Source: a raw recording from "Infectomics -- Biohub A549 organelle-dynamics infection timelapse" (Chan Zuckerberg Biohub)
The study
Live A549 human lung adenocarcinoma cells carrying a fluorescent organelle reporter were filmed on Mantis, a correlative label-free and light-sheet microscope, uninfected or infected with Zika or Dengue virus (MOI 5), to follow organelles over time.

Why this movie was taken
It is one of 12 uninfected control fields (wells B1 and B4) for comparison with the infected wells; no virus or vehicle was added. It was not chosen for what it shows and may be uneventful. Top panel: light-sheet fluorescence, green = SEC61B (endoplasmic reticulum). A viral sensor (magenta) is listed, but this well shows only background there, so its cells appear to lack it. Bottom panel: label-free phase of the same field, one plane. 0.170 µm per pixel; 50 frames, 30 min apart, from 4 h to 28.5 h after the other wells were infected (taking the archive's time as the first frame). The fluorescence is a projection that may not span the cells' whole depth, reduced in size, with gamma 0.7 and fixed contrast; the brightest parts can saturate. Bleaching, drift and focus are uncorrected. Fields of one well can overlap.

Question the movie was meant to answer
How do the endoplasmic reticulum signal and the shape, position and number of uninfected cells behave over about a day, as a baseline for the infected wells?

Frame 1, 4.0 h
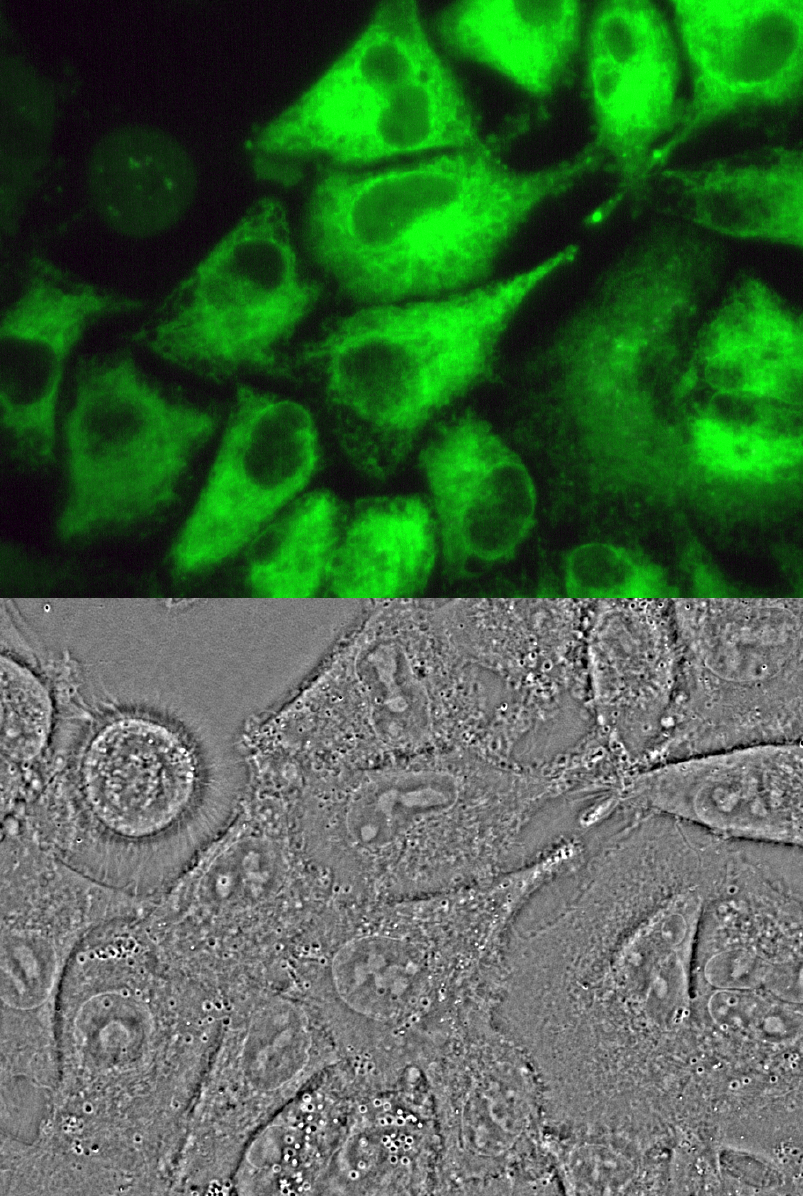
These A549 cells, a lung adenocarcinoma line, are in an attached, largely interphase state, with their endoplasmic reticulum (ER) marked by SEC61B, a subunit of the Sec61 channel through which new secretory and membrane proteins enter the ER. The ER is continuous with the nuclear envelope, so SEC61B rims the nuclei, leaves their interiors dark, and thins from dense perinuclear membrane into a lacy peripheral network. In the cell with the indented nucleus, ER is concentrated in the indentation, where sheets or simply greater cell thickness could raise the signal. Phase, which follows differences in optical density, shows prominent nucleoli, consistent with active ribosome production, and refractile granules, probably lipid droplets or vesicles, abundant in some cells.

Neighbours differ greatly in SEC61B level, probably through unequal reporter expression as well as thickness. On the right, a dim cell spreads a broad, thin lamella with sparse ER; a sharp phase boundary separates it from a much brighter cell or group with several nuclear profiles. Near the cell-free gap, one dim cell has rounded up but remains tethered by radiating retraction fibres; this suggests mitosis, though early detachment or death is possible. A second dim, steep-edged cell lies beside it, cut by the field edge.

Zika and dengue viruses remodel ER membranes to replicate. This uninfected field asks how much ER, shape, position and cell number change over a day without virus.

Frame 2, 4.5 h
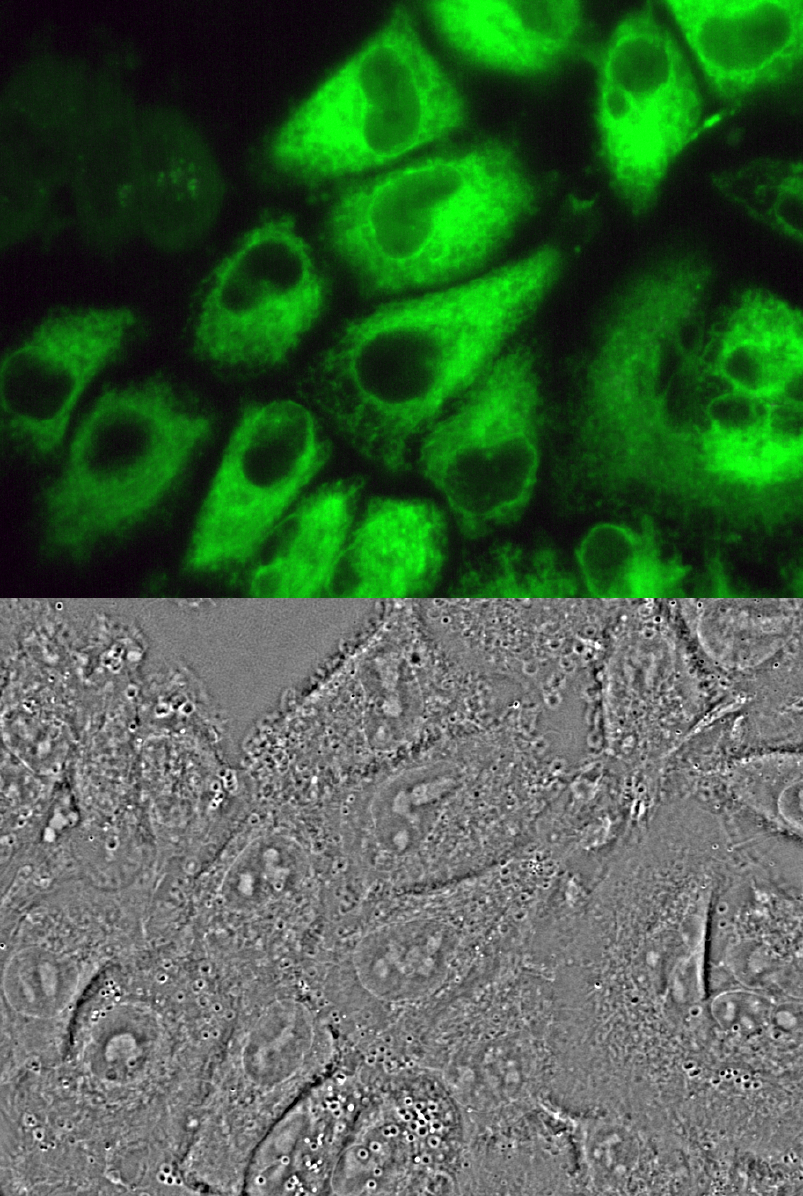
The rounded cell has probably divided and re-spread within 30 minutes, which argues against death. Its refractile sphere and retraction fibres are gone, and where it stood two abutting, dimly labelled cell bodies lie on either side of a straight boundary, each with bright puncta like those in the sphere. They are probably its daughters re-spreading along the fibres, which keep adhesions in place through mitosis in other cells. Cytokinesis fell between frames, so this stays unproven. The steep-edged dim cell at the field edge has spread beside them, with its own round nucleus, and together the three cover much of the former gap.

Elsewhere the cells crawl and reshape while keeping their ER layout. The indented-nucleus cell no longer shows its long ER-filled process toward the junction of several cells, and the tapered cell's tip is blunter, probably through tail retraction by actomyosin. Sharper nuclear rims and darker nuclear interiors suggest the focal plane also shifted, which could hide thin processes and explain a mean SEC61B signal about 13% lower. The upper cell's two apparent nuclear profiles now form one elongated nucleus, so they were probably lobes.

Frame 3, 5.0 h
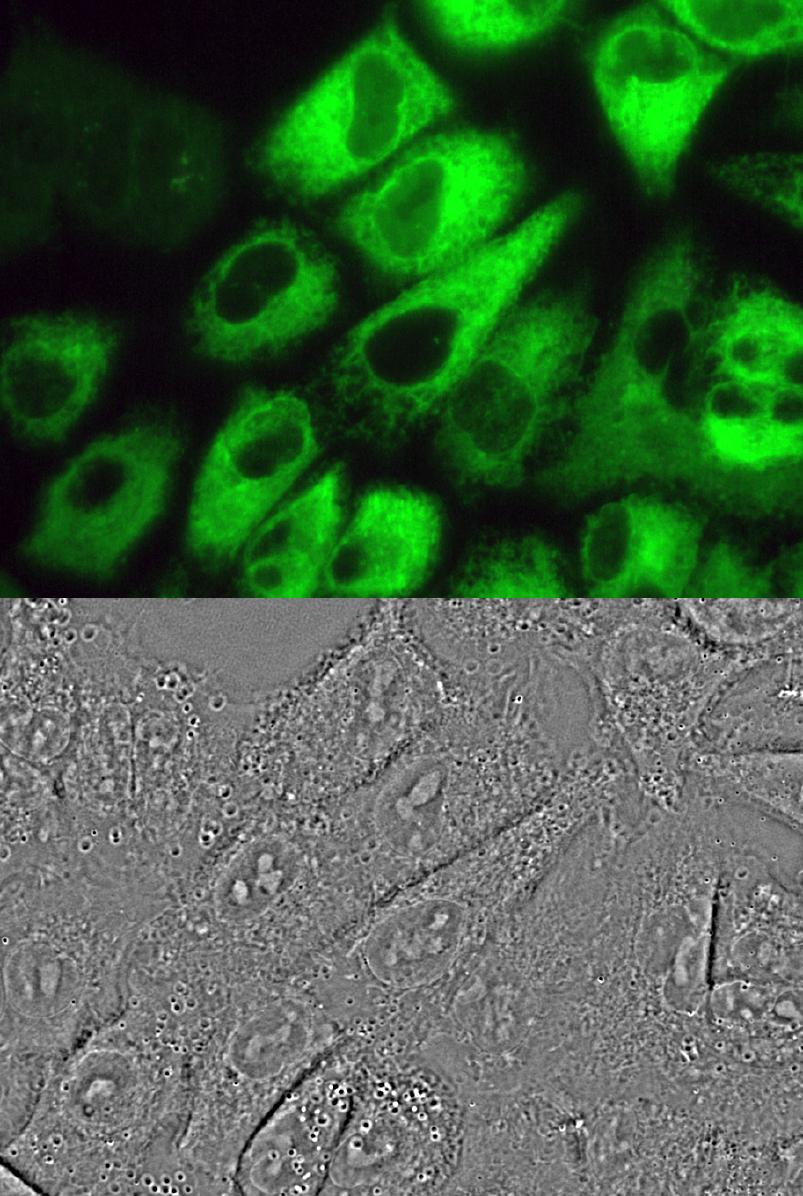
These A549 cells are crawling and stretching without any visible loss or fragmentation of their ER. The tapered cell, blunter last time, has re-extended its ER-filled arm into the junction between neighbours, so that shortening was reversible. Its nucleus has become egg-shaped with its narrow end toward the arm, probably deformed by actomyosin tension or crowding. The opposite edge keeps its open ER network. In other cells, microtubules help carry ER into extensions, though here the whole cytoplasm may simply be moving.

The neighbour below is migrating upward, between the tapered cell and the dim lamella: its nucleus has moved about 13 µm in 30 minutes, through formerly ER-rich cytoplasm, and has lost its indentation, while its trailing edge has followed. Haze over the nucleus suggests a different optical level, which may exaggerate the rounding. The broad dim cell has reshaped its lamella, and its own nucleus now shows as a lobed, ER-free space, still separated from the bright neighbour by a sharp boundary in phase.

The two dim cell bodies by the gap remain spread, and in phase two narrow nuclei with nucleoli face each other across a straight boundary. This fits early G1 daughters but does not prove division. No new rounding or death is evident.

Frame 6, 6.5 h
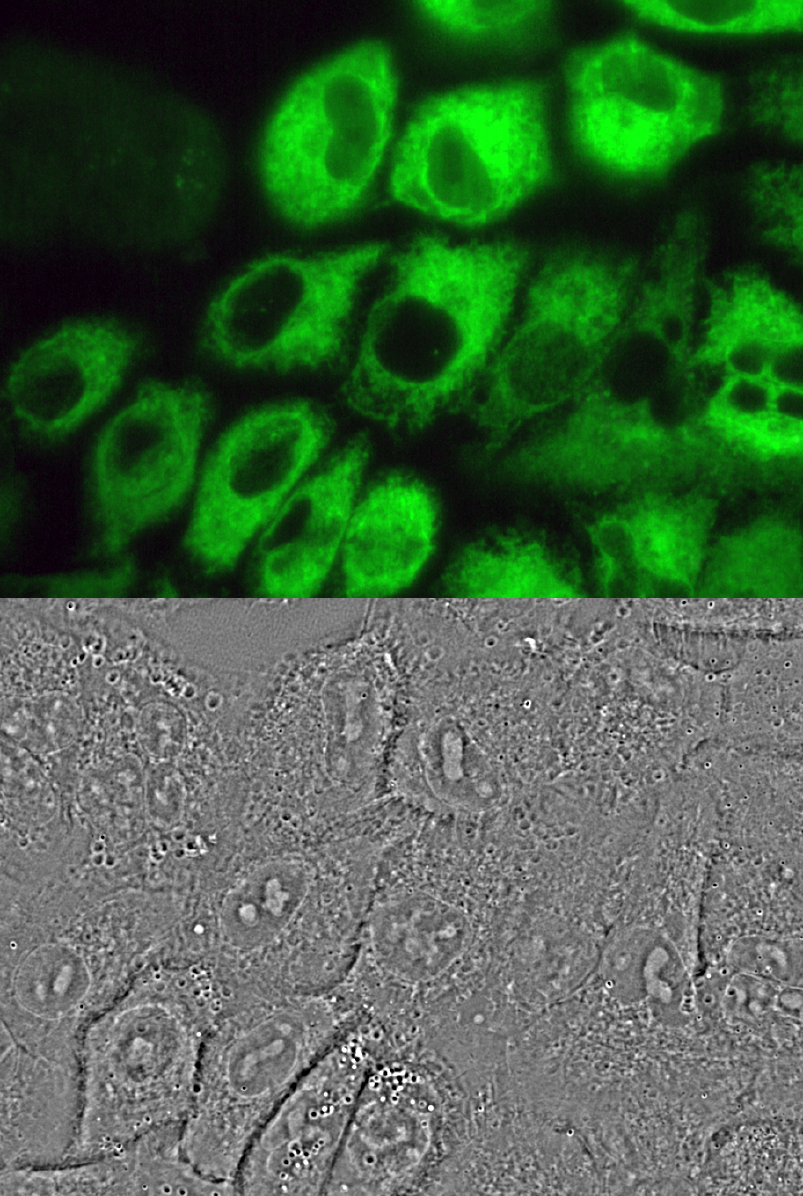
These A549 cells are rearranging against one another while keeping a continuous ER. The tapered cell steadily withdraws its long arm over these 1.5 hours, and its ER gathers into a broad, blunt mass beside a rounder nucleus. That fits tail retraction by actomyosin and relief of the tension that probably shaped the nucleus. The neighbour to its left grows a pointed, ER-filled process along the space opening between cells, while the cell above moves away. The triangular cell blunts its tail within the first 30 minutes. The migrating cell beside the tapered cell keeps advancing, so that its nucleus now lies next to the lobed nucleus of the dim lamella cell.

The small cell-free pocket near these cells closes progressively, presumably covered by advancing lamellae. Phase shows cytoplasm where SEC61B is nearly absent, so dark spaces between cells are partly thin, ER-poor margins. The lower-left cell becomes compact and steep-edged, probably by contraction.

In the dim area by the gap, a boundary still runs between the presumed daughters' nuclei at 6.0 h but is indistinct by 6.5 h, when about three nuclear profiles lie beside the third cell's nucleus. Two daughters, one with a lobed or split nucleus, remain likely; overlapping cells are possible. No death is evident.

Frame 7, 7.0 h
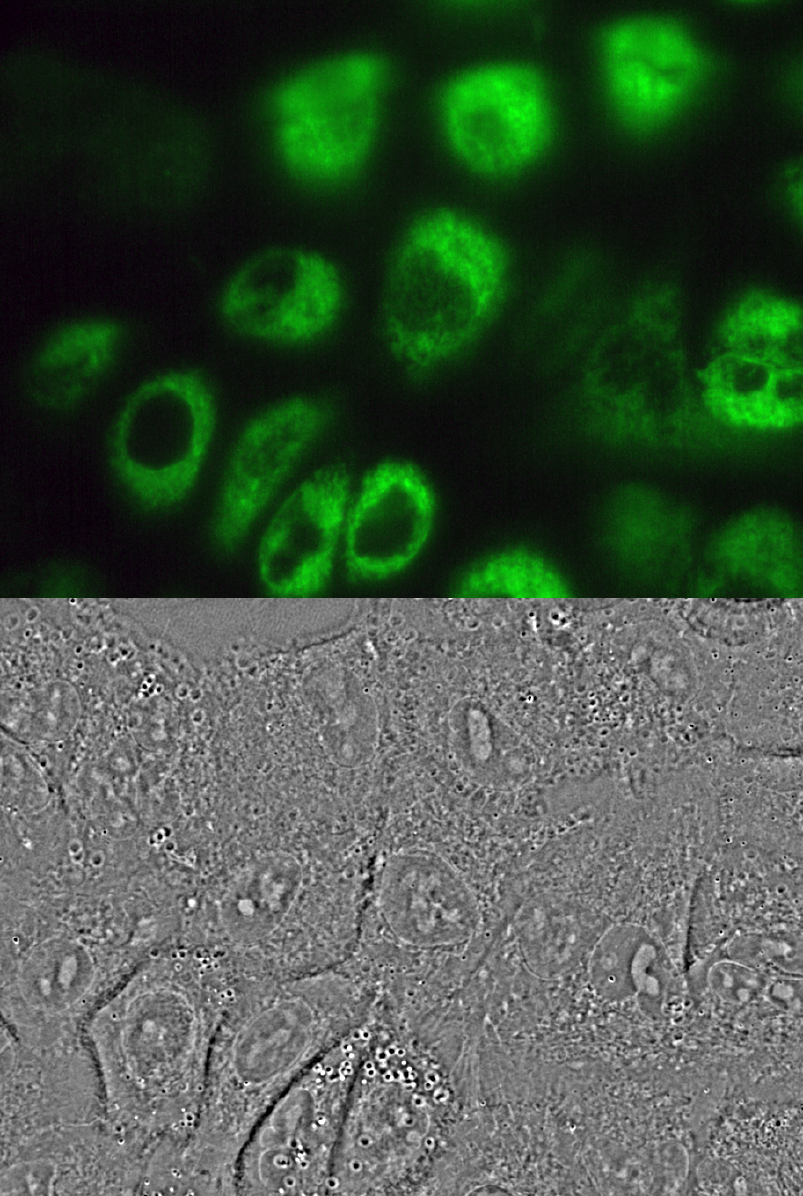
The cells have probably not lost or collapsed their ER. The light sheet appears to have sampled a higher level, so the sudden shrinkage and dimming of SEC61B in nearly every cell cannot be read as biology. Phase still shows spread cytoplasm, the same nuclei and nucleoli, and no wave of rounding or blebbing.

The shift does reveal cell shape. The thin, ER-poor margins drop out first, leaving domes of ER around and above the nuclei. The central cell's nucleus, dark at 6.5 h, now lies under a fine ER mesh, as expected near its top. The lower-left cell and the right-hand cell of the granule-rich pair instead show clear nuclear holes ringed by ER where membrane had veiled the nucleus, so their nuclei probably sit higher in taller cells.

The apparent loss of the left neighbour's pointed process is therefore not reliable evidence of retraction. In phase, the dark boundary between the two upper cells fades, suggesting closer contact or flatter edges. No division or death is evident.

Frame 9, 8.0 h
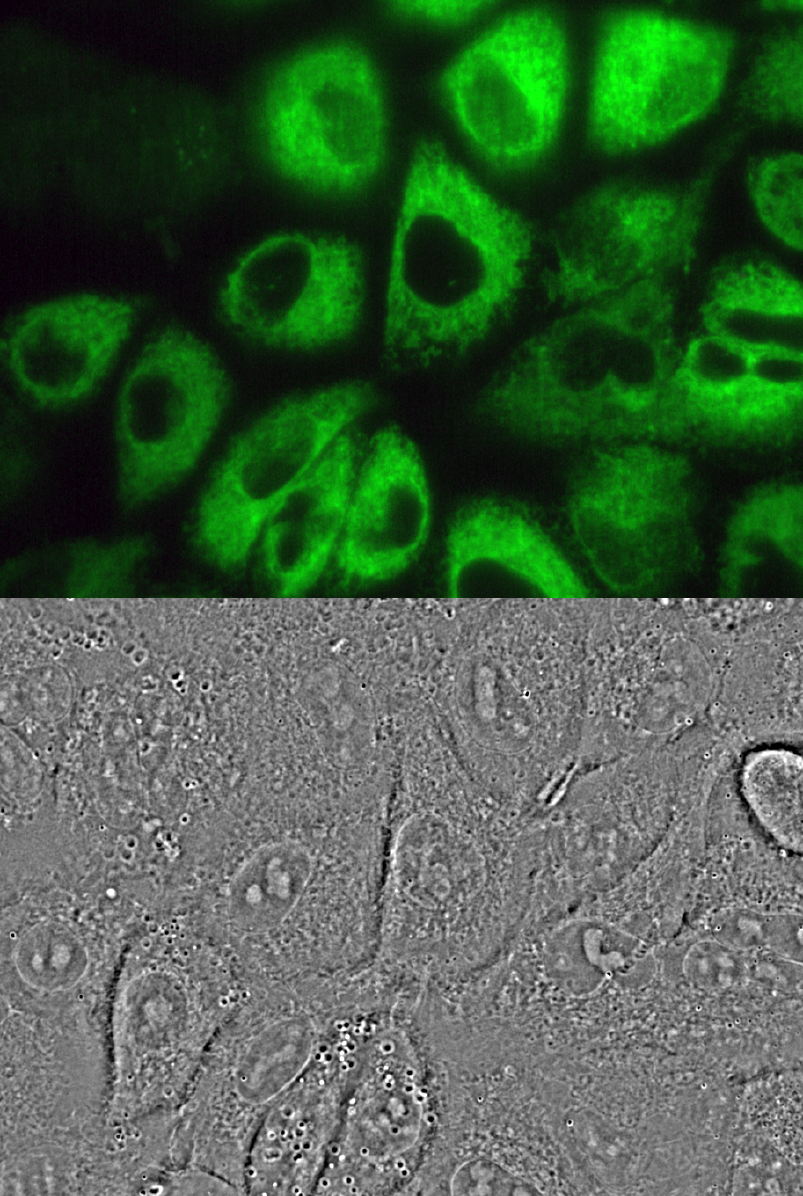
The ER is intact: SEC61B networks reappear broadly across the cells as the sampled level moves back down, supporting the optical reading of the 7.0 h shrinkage. The central cell's veiled nucleus is again a clear, ER-free hole. Its pointed upper end and straight side, also visible in phase, are real reshaping, probably protrusion and cortical tension along the contact with its neighbour.

The dim region on the right holds two distinct cells. The upper one is the migrating cell, which has crept up past the lamella; its nucleus has moved about 47 µm since 4.5 h, near 13 µm per hour, so it is an immigrant and not a division product. The lower one owns the lamella and has a kidney-shaped nucleus with ER packed into its notch. Beside that nucleus a separate ER-rimmed hole 3–4 µm wide, seen since 5.0 h, could be a micronucleus or a vacuole. The brighter cell next to them still has several nuclear profiles enclosed by ER, so it may be multinucleate or lobed.

At the right margin, a steep-edged, rounded cell comes into view by 7.5 h and shows more by 8.0 h. Mitotic rounding, contraction or inward movement could explain it. The upper cell-free gap closes by 7.5 h, probably under spreading lamellae.

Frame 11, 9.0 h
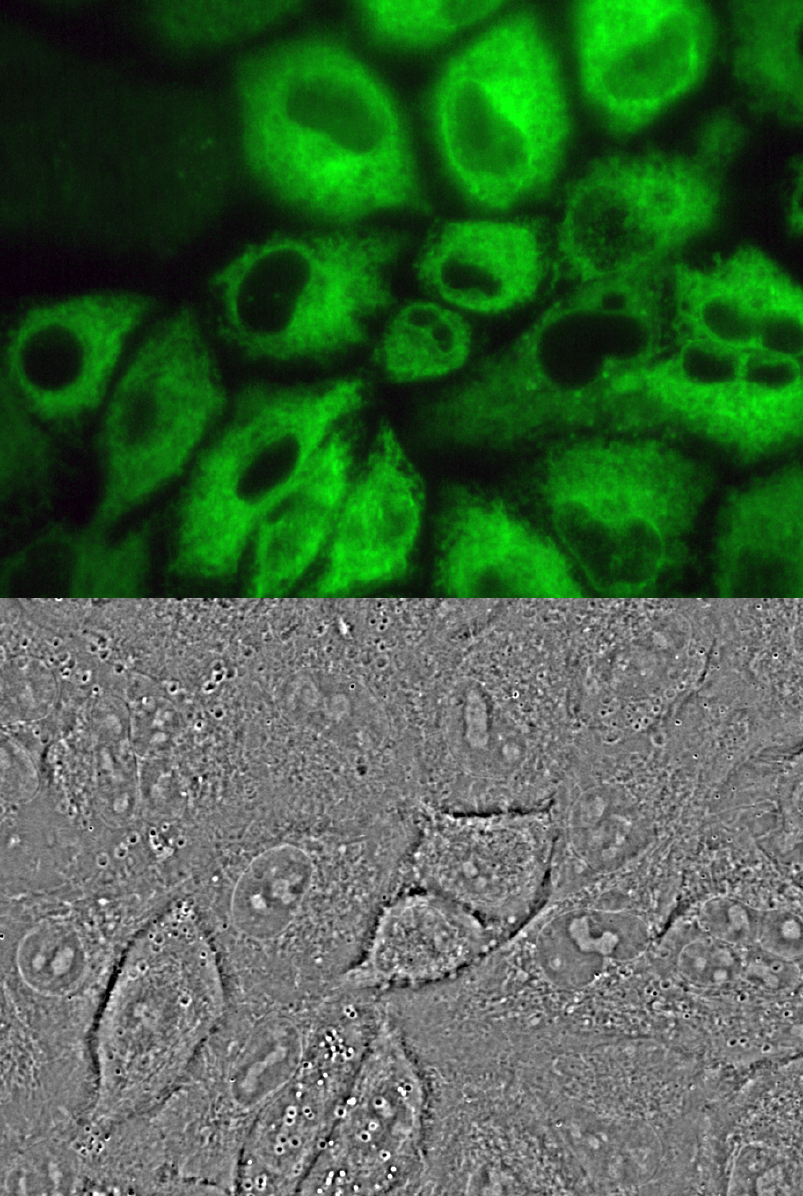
The central cell divides within this hour, the first division in this movie that can be followed from mother to daughters. At 8.0 h it was spread, with an intact nucleus. By 8.5 h it is a sphere, probably through cortical actomyosin tension and osmotic pressure, as in other mitotic cells. Phase no longer shows its nuclear outline and nucleoli, and reticular SEC61B-marked ER surrounds an irregular ER-poor centre where chromosomes and spindle presumably lie. This fits open mitosis around metaphase, with nuclear-envelope membrane absorbed into the ER.

By 9.0 h two abutting daughters have inherited bright ER and begun to flatten. ER-free, probably re-forming nuclei appear curved in one and divided into small compartments in the other. Their unequal profiles may reflect height or tilt. Anaphase and furrowing fell between frames.

The neighbours to the left and above extend ER toward the vacated space. The lower-left cell becomes steeper-edged with a veiled nucleus, suggesting contraction; the right-margin round cell has flattened or left.

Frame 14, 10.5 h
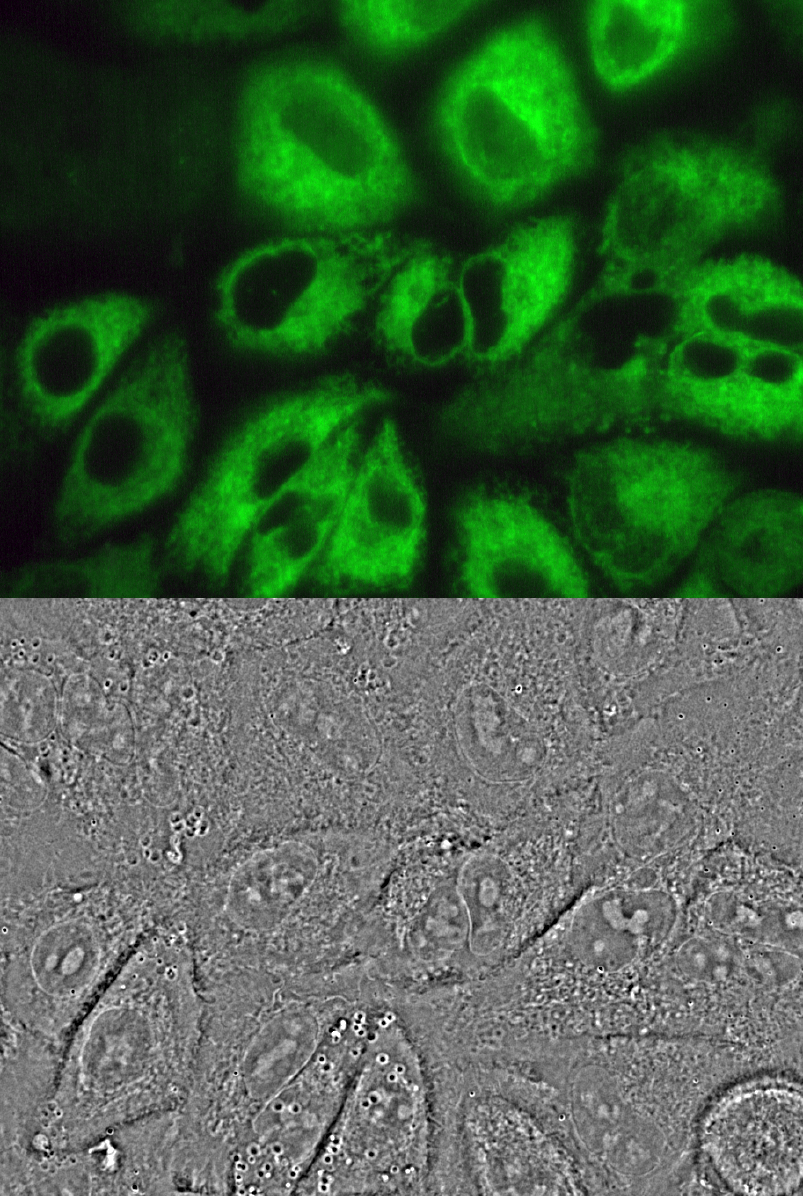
The two daughters are completing mitotic exit and rebuilding interphase architecture. At 9.5 h their nuclei are narrow or partly divided profiles pressed toward the shared boundary, with most SEC61B-marked ER on the far sides. By 10.0 h each has a smooth ER rim, and phase shows nuclear outlines and nucleoli, consistent with chromatin decondensation and resumed ribosomal RNA synthesis. The nuclei are fuller by 10.5 h, probably swelling by nuclear import while connected ER supplies membrane. The left daughter's compartments now form one nucleus, with a short ER-marked line that may be an envelope fold. Both daughters spread unevenly, and their interface turns more upright, but they stay in contact; abscission cannot be judged.

The lower-left cell again shows a clear nucleus and nucleoli without dividing, so its contraction was reversible. At the lower-right margin, a cell with granular cytoplasm becomes a refractile sphere by 10.5 h, possibly entering mitosis. No death is evident.

